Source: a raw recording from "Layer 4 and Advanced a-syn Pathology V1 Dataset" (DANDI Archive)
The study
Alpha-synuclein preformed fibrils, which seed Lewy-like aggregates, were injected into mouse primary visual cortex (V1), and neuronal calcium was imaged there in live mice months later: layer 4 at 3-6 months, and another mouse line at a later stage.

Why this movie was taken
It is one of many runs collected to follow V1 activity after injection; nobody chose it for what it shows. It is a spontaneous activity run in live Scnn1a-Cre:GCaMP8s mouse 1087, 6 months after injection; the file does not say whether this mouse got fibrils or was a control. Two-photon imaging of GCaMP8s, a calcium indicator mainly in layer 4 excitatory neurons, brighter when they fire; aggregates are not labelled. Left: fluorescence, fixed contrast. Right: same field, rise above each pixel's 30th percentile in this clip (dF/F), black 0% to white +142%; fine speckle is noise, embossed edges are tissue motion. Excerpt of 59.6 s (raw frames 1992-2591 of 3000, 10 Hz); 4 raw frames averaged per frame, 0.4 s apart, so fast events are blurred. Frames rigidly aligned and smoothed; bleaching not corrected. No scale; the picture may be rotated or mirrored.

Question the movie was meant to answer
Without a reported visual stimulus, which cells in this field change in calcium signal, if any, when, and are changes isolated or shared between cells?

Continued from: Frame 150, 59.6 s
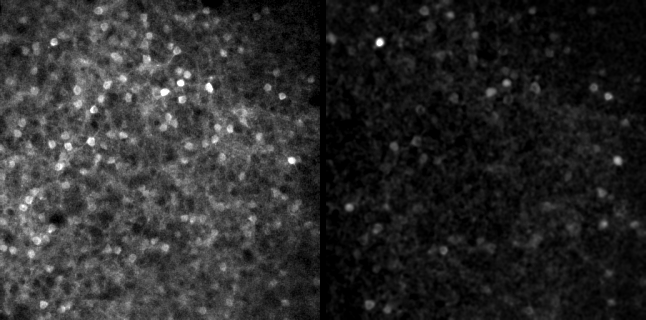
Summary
In healthy V1, layer 4 excitatory neurons combine thalamic input with recurrent excitation while inhibition limits shared firing. GCaMP8s reports the calcium that enters as they spike. Here, activity was sparse and kept changing hands. A dozen or so clearly raised cells at 0.0 s gave way to a largely different set by 14.0 s, then to a deep lull at 17.6–18.8 s. Recovery was staggered, and one left-central neuron burst largely alone at 22.8–24.8 s before fading over several seconds. After another lull near 31 s, neurons joined one by one until about two dozen were clearly raised at 37.2 s. Activity thinned again by 44.8 s and moved mainly to right-flank cells by 48.8 s. An upper right-central neuron then stayed intense from 52.0 to 58.4 s as close neighbours joined. Some neurons returned: an upper-left soma was intense at both 37.2 and 59.6 s. Diffuse signal rose and collapsed repeatedly, but resting somata followed it closely, so most of this was whole-image brightness, with some focal shifts and at most a small share of neuropil calcium.

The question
The movie answers this partly. Many scattered somata change, mostly separately: the left-central burst at 22.8–23.6 s occurs with close neighbours only weakly raised, and the right-flank burst around 46.4–56 s outlasts the field-wide brightening at 47.6 s. Some changes overlap locally, as in the left-edge cells at 24.8–26.0 s and the right-central cluster at 54.4–57.2 s. No field-wide volley of strong somatic activity appears, though somatic lulls near 18 and 31 s are shared and survive allowance for brightness. Rapid field-wide dimming and brightening cannot be read as shared activity, and cells that dropped below baseline at 49.2 s and recovered by 50.4 s indicate focal movement. Sampling at 0.4 s blurs firing order, saturation hides peaks, and weak labelling may hide cells. Fibril effects cannot be judged.

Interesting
1. Several neurons hold high calcium for seconds, including the upper right-central cell at 52.0–58.4 s. This could mean repeated spiking or slow calcium clearance. Repeated spiking is favoured: in fibril-seeded mouse cortex imaged with a GCaMP, transient decay was unaltered [PMC8643497], though layer 4 was not the subject there. The plateau is secure; its cause is not. Targeted electrical recording during imaging would separate them, and comparing fibril with control mice would test for pathology.

2. The upper right-central pair changes its timing: the upper cell jumps first at 40.4–40.8 s (though the lower was already weakly raised) and at 49.6 s, the upper bursts again at 42.4–44.8 s with the lower only modestly raised, and the lower bursts from 52.0 s as the upper fades. Shared input with varying strength fits better than fixed serial excitation. I am moderately confident in the changing order, less in its cause. Faster imaging with single-cell optogenetic stimulation could test for connection.

3. Somatic bursts persist while the diffuse signal falls to its floor, as at 38.0 and 44.8 s. This does not show that firing dissociates from neuropil, because resting somata dim nearly in step with the neuropil. Whether neuropil calcium varied at all is uncertain. Repeat with a calcium-independent reference fluorophore, axial motion correction, and pupil and running measurements; a reference that flickers too would settle it.

